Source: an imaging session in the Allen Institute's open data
# Two-thirds of a millimetre decides which motor cortex cells answer a reward

Four neurons in this mouse's motor cortex look, on average, like reward cells. They are quiet while the animal waits for water and strongly active once it drinks. Yet on 13 of 84 rewards the group stayed all but silent, although the water valve opened as usual and the mouse licked at its usual rate. These were exactly the 13 trials on which the motorised water port had stopped one step short, about 0.7 mm farther from the mouth. A fifth cell did the opposite and more than doubled its response.

The session was designed to train a single neuron, and it shows no clear sign of learning. Its accidental variation in port position shows instead how finely some cells in the upper layers of motor cortex follow the physical situation at the mouth.

## The circuit and the task

Layer 2/3 of primary motor cortex combines input from sensory cortex and thalamus and passes its output to the deeper layers that command movement. Here 27 hand-picked cells, 125 µm deep, were imaged about 19 times a second in a head-fixed, five-month-old male mouse. Its excitatory neurons carried the slow calcium indicator GCaMP6s. Activity is given as the percentage rise in fluorescence over a cell's baseline.

One cell, the conditioned neuron, controlled the port. Each trial began with the port withdrawing, followed 0.18 s later by a tone. Whenever the cell's fluorescence exceeded a threshold, the port stepped toward the mouse, 0.685 mm at a time and faster for brighter signals. Nine steps within ten seconds brought it into the reward zone, where a lick released water. The mouse earned 84 rewards in 93 trials over 17 minutes. The same cells were imaged at rest before and afterwards. A masking flash of light, one to four seconds long, came on 2.2 s after each reward and after each miss. Flashes were also given in the later rest.

The port stopped advancing at the rewarded lick and stayed put, typically for 6.7 s, until the flash was over and the conditioned neuron had fallen quiet. A very prompt lick could therefore halt it after nine steps, at 6.2 mm: a "short stop". Otherwise it went on to 6.85 mm or to its 7 mm limit, both called "close" here.

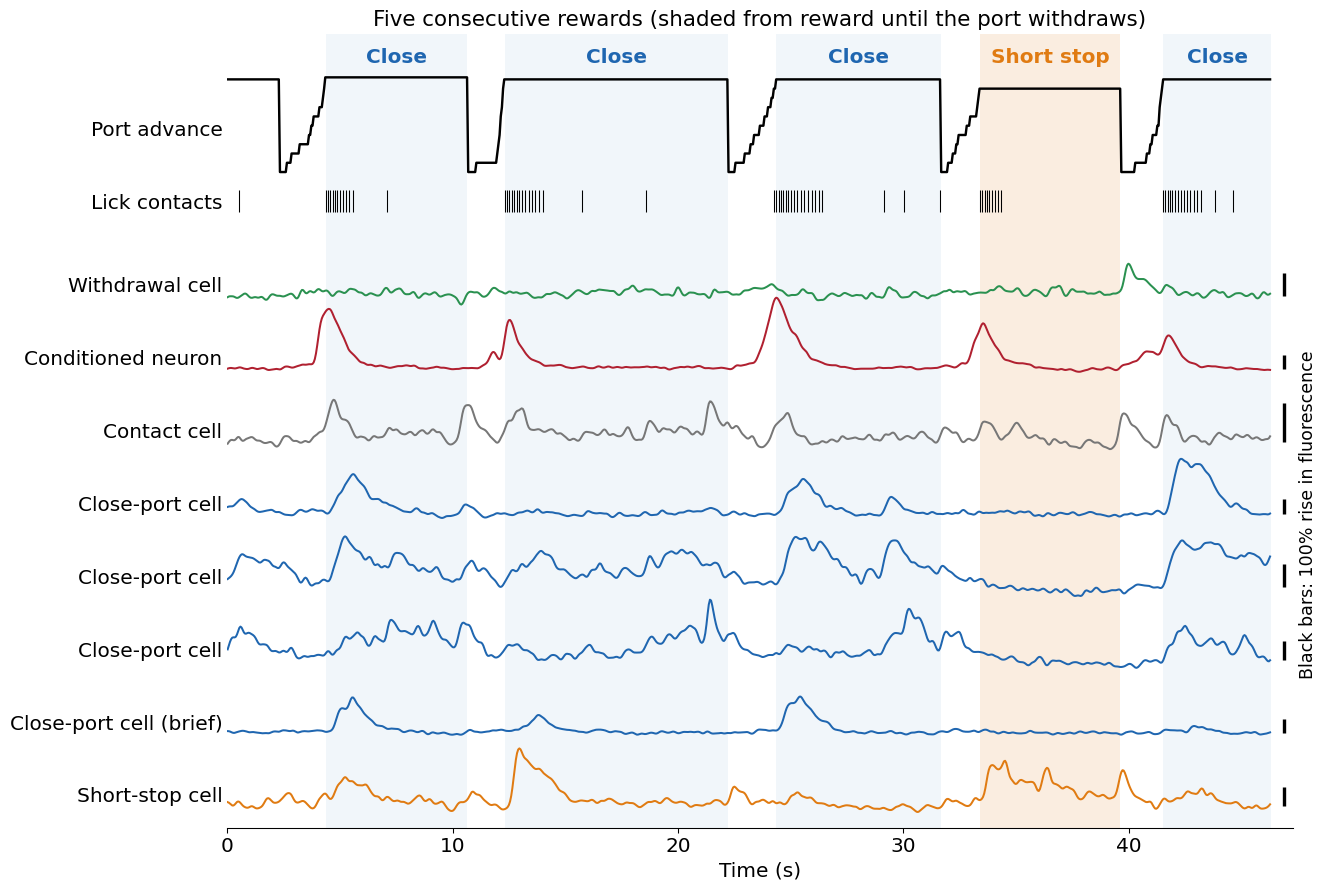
Five consecutive rewards introduce the cells. The conditioned neuron bursts as the port arrives. A "contact cell" rises with the first lick, and the "close-port cells" follow, except on the one short stop. In all, ten of the 27 cells had large responses tied to trial events. The other 17 changed little on average.

## The cells that follow the port

### 1. One step of the port switches four cells on or off

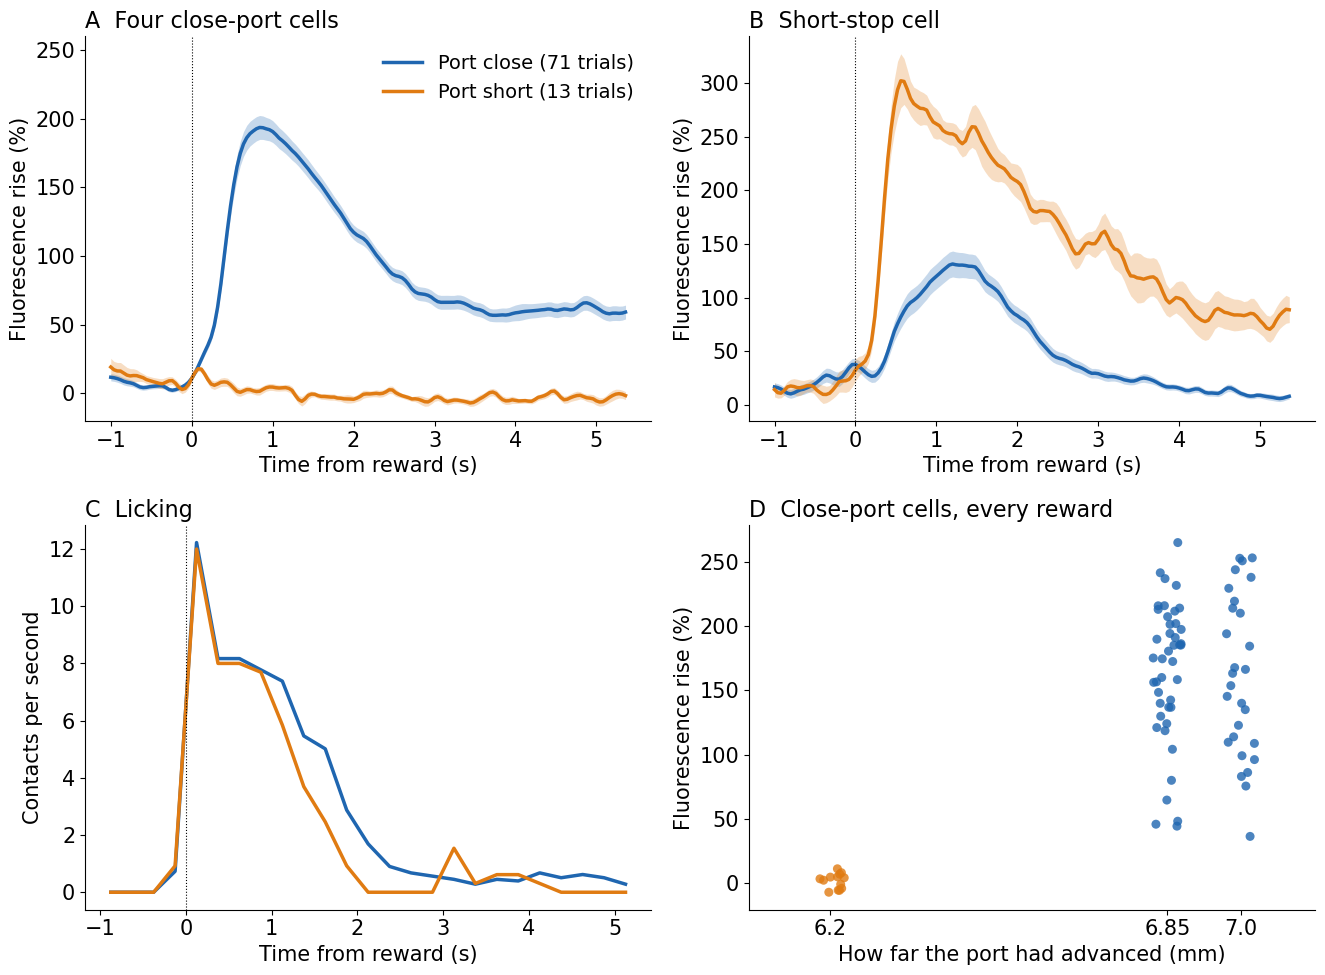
Between 0.3 and 1.8 s after reward, the four close-port cells rose by an average of 163% when the port was close and by 2% when it was short (A; shading shows standard errors). The two sets of trials did not overlap. The group's largest response on a short stop was 11%, and its smallest with the port close was 37% (D). The further 0.15 mm between the two close positions made no detectable difference.

The "short-stop cell" had the reverse preference, rising by 256% on short stops and 106% otherwise (B). The contact cell responded similarly in both positions. Activity in the 26 non-conditioned cells identified the port's position on 81 of 84 held-out trials, where always guessing "close" would score 71.

The simpler explanations fail. Short stops were scattered from trial 7 to trial 86, so slow drift cannot produce the effect. Brain displacement, sampled about once a second, differed by less than a micrometre. The cells also changed in opposite directions, which a general change in background glow would not cause. The mouse licked 8.2 times a second in both positions (C).

Short stops did come with prompter first licks, somewhat smaller bursts in the conditioned neuron and shorter drinking bouts (1.4 s against 1.8 s). But close trials that shared any one of these features still gave responses of 136–170%. Even on nine trials where the tenth step beat the lick by less than 20 ms, the cells rose by 178%.

The difference emerged about 0.2 s after reward, around the third lick. Before reward, the cells said little about where the port would stop. The contact cell reached half its peak within one image frame of the rewarded lick. One close-port cell did so at 0.18 s, and it began to rise with that lick even on short stops. The other three took 0.40–0.44 s.

That delay suggests these three are not reporting the first touch of the tongue. More probably they reflect what happens once the mouse has found the port: a shorter tongue stroke, a different set of the jaw, or the port brushing the lips. Whisker touch is also possible, since in the published version of this task the port carries a pole that the whiskers can feel (Daie and colleagues, bioRxiv preprint, 2026). Neurons in tongue and jaw motor cortex are known to encode lick direction (Mayrhofer and colleagues, Neuron, 2019), and sensitivity to distance would be a natural counterpart. This session cannot separate touch from movement, and the amount swallowed was not measured. It does show that water delivery and rhythmic licking are not enough to drive these cells.

### 2. The two patterns trade off even when the port does not move

Among the 71 close trials, three of the close-port cells varied together from one reward to the next, with pairwise correlations of 0.53–0.74. The short-stop cell moved against this trio, with a correlation of −0.63. The opposition appeared in both halves of the session. It remained at −0.53 after allowing for time in the session, brain motion, background fluorescence, waiting time and licking. The fourth close-port cell varied independently of the trio (0.04), so a shared preference for position does not guarantee shared fluctuations.

One result goes against a pure code for position. With the port close, the trio responded more after waits longer than three seconds than after quicker trials (205% against 143%). Recent history may account for much of this. Quick trials gave 132% when they followed a close stop, which had just driven the trio, but 180% on the 11 occasions when they did not.

The cells may therefore adapt and need several seconds to recover. Alternatively they may follow the relation between mouth and port, which depends on the animal's posture as well as on the motor. The trio and the short-stop cell could also suppress each other through local inhibitory neurons, but opposite tuning to one unmeasured movement would give the same result.

### 3. Activity outlasts drinking and ends when the port leaves

Drinking was over in about two seconds. One close-port cell then returned to baseline, but the trio carried on. From four seconds after reward until the next trial, it averaged 85% above baseline if the port was close and stayed at baseline if it was short. After short stops, the short-stop cell carried the lingering activity instead, at 67% compared with 10% after close stops. Four to five seconds after the reward, the population still identified the port's position on 82 of 84 held-out trials. The masking flash is an unlikely cause, because it came in both positions and did not activate the trio after misses.

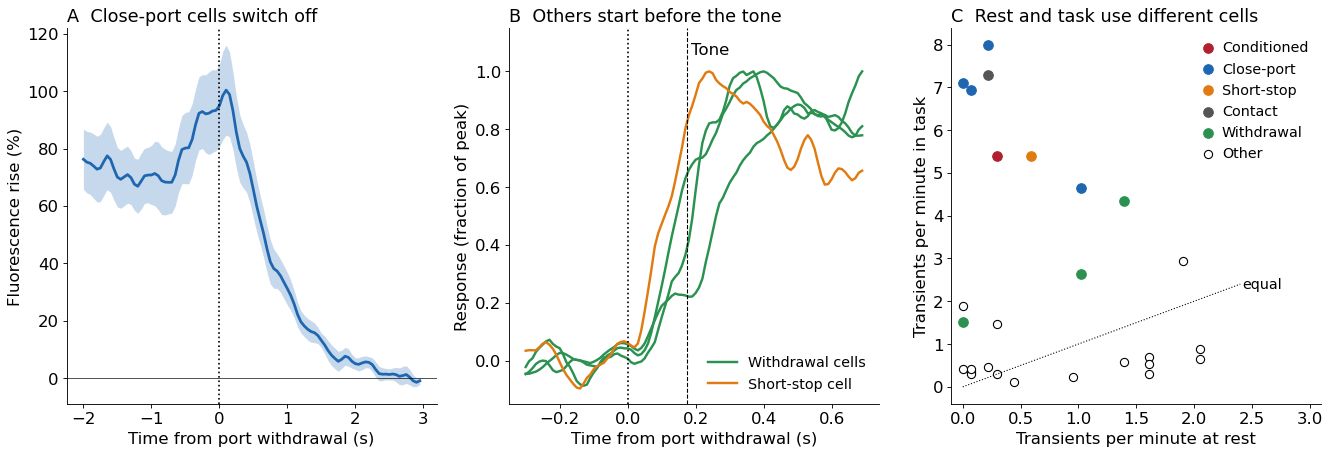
When the port withdrew, the trio switched off (A). On 23 occasions when the next reward came late enough to leave a clear view, its signal fell from 81% to 6% within about two seconds, halving in 0.75 s. Elapsed time alone does not explain this. At 8.5 s after reward, the trio stood at 98% on ten trials where the port was still present and at 2% on 19 where it had gone. The long stays were not random, however, and had begun with somewhat higher activity.

Such lingering activity could be mistaken for a memory of reward, but continuing input is more likely. Stray contacts with the port, after drinking had ended, followed 48 of the 71 close stops and only 1 of the 13 short stops. The trio rose further with those contacts. Even after three seconds without a contact it remained 46% above baseline, so it may also follow mouth movements or light touch that the lick sensor misses. The close port seems to sit at the edge of the mouth, and the short port just beyond it.

### 4. The trial's first responses come before the tone

Three other cells, the "withdrawal cells", became active at the start of trials, and the short-stop cell joined them (B). All four began to rise 0.06–0.12 s after the port started back, give or take one 0.05 s image frame, and so ahead of the tone at 0.18 s. The earliest trial signal in these cells is therefore the port's movement, whether felt or heard. Two of them made most of their rise after the tone, which may have contributed. But the tone was the same on every trial, whereas the withdrawal cells averaged 90% when the port left after a reward and only 24% when it left from farther away, after a miss.

These responses were intermittent. The withdrawal cells rose by more than half their baseline on 27–69% of the trials that followed a reward. The size of their responses only weakly foretold a quick reward (correlations of −0.17 to −0.24 with waiting time), and two of the three responded about as well on the six such trials that ended in a miss. They probably register the port's departure, or the animal's reaction to it, with little influence on the outcome.

### 5. The drinking pattern is absent at rest

At least two cells of the trio were active together for 29% of the task. This never happened in the four minutes of rest before the task or the ten minutes directly after it, when each of the three was nearly silent. Their joint activity therefore seems to depend on a common drive, and it did not recur spontaneously at a level this indicator could detect.

Resting activity was a poor guide to task activity (C). Across the 27 cells, rates of calcium transients at rest and in the task were unrelated (correlation −0.09). Yet the two rest periods agreed well with each other (0.67), so the circuit returned to much the same resting pattern.

Some cells may have been suppressed by the task. Of eight cells that lacked large trial responses but were active in the first rest period, seven were less active in the task than in the later rest. The group's median was 0.6 transients a minute against 1.5. This is only suggestive (p = 0.11), and it held only for large transients. The eighth cell was clearly selective for waiting. It gave about ten transients a minute during long waits for the port and about one a minute while the port was at the mouth.

In whisker motor cortex, about half of layer 2/3 neurons reduce their firing when movement starts (Sreenivasan and colleagues, Neuron, 2016). The seven cells here, however, were no quieter during drinking than in the rest of the task. Any suppression is more likely to come from the animal's general state than from licking itself.

## The cell that moved the port

### 6. The conditioned neuron performed from the first trial

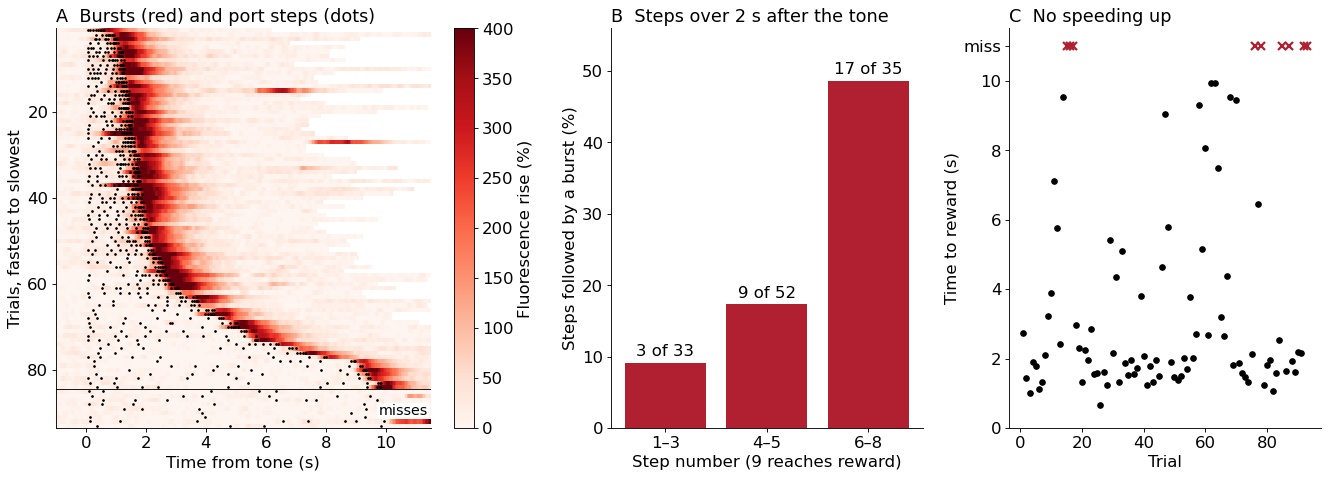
The conditioned neuron gave a large burst on each of the 84 rewarded trials and none within the time limit on the nine misses (A). The median burst raised its fluorescence by about 380%. It began 0.46 s before the first lick contact and peaked 0.1 s after reward, whether the reward came after one second or ten. Much of this link to reward is built in, because a burst drives the port home.

Mice in this kind of task usually improve over tens of trials as the conditioned neuron's activity grows (Daie and colleagues, bioRxiv preprint, 2026). This mouse had little to improve. Its first burst reached about 460%, although the cell had produced no such burst in the preceding rest. The first ten trials were all rewarded, in a median of 1.8 s, compared with 2.0 s for the whole session (C). Bursts grew modestly relative to a fading baseline, but not reliably in absolute brightness.

Performance actually declined, with six of the nine misses in the last 18 trials. By then the baseline had dimmed and the threshold had been raised slightly. Drinking bouts also shortened over the session, so waning thirst may have contributed.

The cell is not simply a lick detector. Across 78 episodes of stray contact after drinking, its median rise was only 4%. It also burst five times between trials with no contact at all. The best guess is that it takes part in the movement that opens a drinking bout, such as opening the mouth or reaching with the tongue. The sensor cannot register licks that miss the port, so the burst need not precede the movement itself. The task appears to have used a response the animal already had, whether natural or acquired on earlier days.

### 7. On slow trials, the port may trigger the burst that brings it in

The port did not need a burst to start moving. The threshold lay within the ordinary flicker of the cell's baseline signal, which exceeded it in 16% of frames while the mouse waited. The port therefore crept forward, taking two to eight steps even on misses. On rewarded trials, a median of five of the nine required steps came before the burst had taken effect.

Most bursts, 53 of 84, began within two seconds of the tone. After that, the nearer the port came, the more likely a burst was (B). A burst began within half a second after 9% of first to third steps, 17% of fourth and fifth steps, and 49% of sixth to eighth steps. But the port also comes nearer when the cell is already brighter. Allowing for elapsed time, preceding brightness and the pace of stepping leaves the effect of position uncertain (p = 0.005 to 0.14, depending on how these are measured).

One possibility is a feedback loop that runs through the animal. Small fluctuations bring the port within sensing range, the mouse starts to reach for it, and the neuron bursts and pulls the port the rest of the way. The loop could also explain some of the late misses. In the last third of the session the baseline crossed threshold in only 10% of waiting frames, against about 20% earlier, so the port crept more slowly.

Quick trials, which were the majority, look different. On the 60 rewarded within three seconds, the cell's signal rose by 13% just after the tone, compared with 4% on slower trials, while the background rose by 2–3% in both. Their bursts also began farther out, after about four steps rather than seven, and 23 needed no more than three. The start of a trial can probably prompt the burst directly when the animal is ready. Because cell and port each affect the other, only moving the port independently could prove which one leads.

## What to take from one session

These are 27 selected cells in one mouse, so the proportions do not describe motor cortex in general. One withdrawal cell is small and noisy enough to be only a fragment of a neuron. Port position was inferred from motor steps, its effect was discovered after the fact, and face and paw movements were not measured. A later recording with pulses of blue light is left aside, because the signal was blanked during each pulse, as is a final, dimmer rest period.

Within those limits, five of the six non-conditioned cells that responded strongly during drinking depended on a difference in port position of less than a millimetre. Averaged over trials, they would have passed for reward cells, and some for cells that remember a reward. Their activity is better explained by where the port was and what the mouth was probably doing about it.

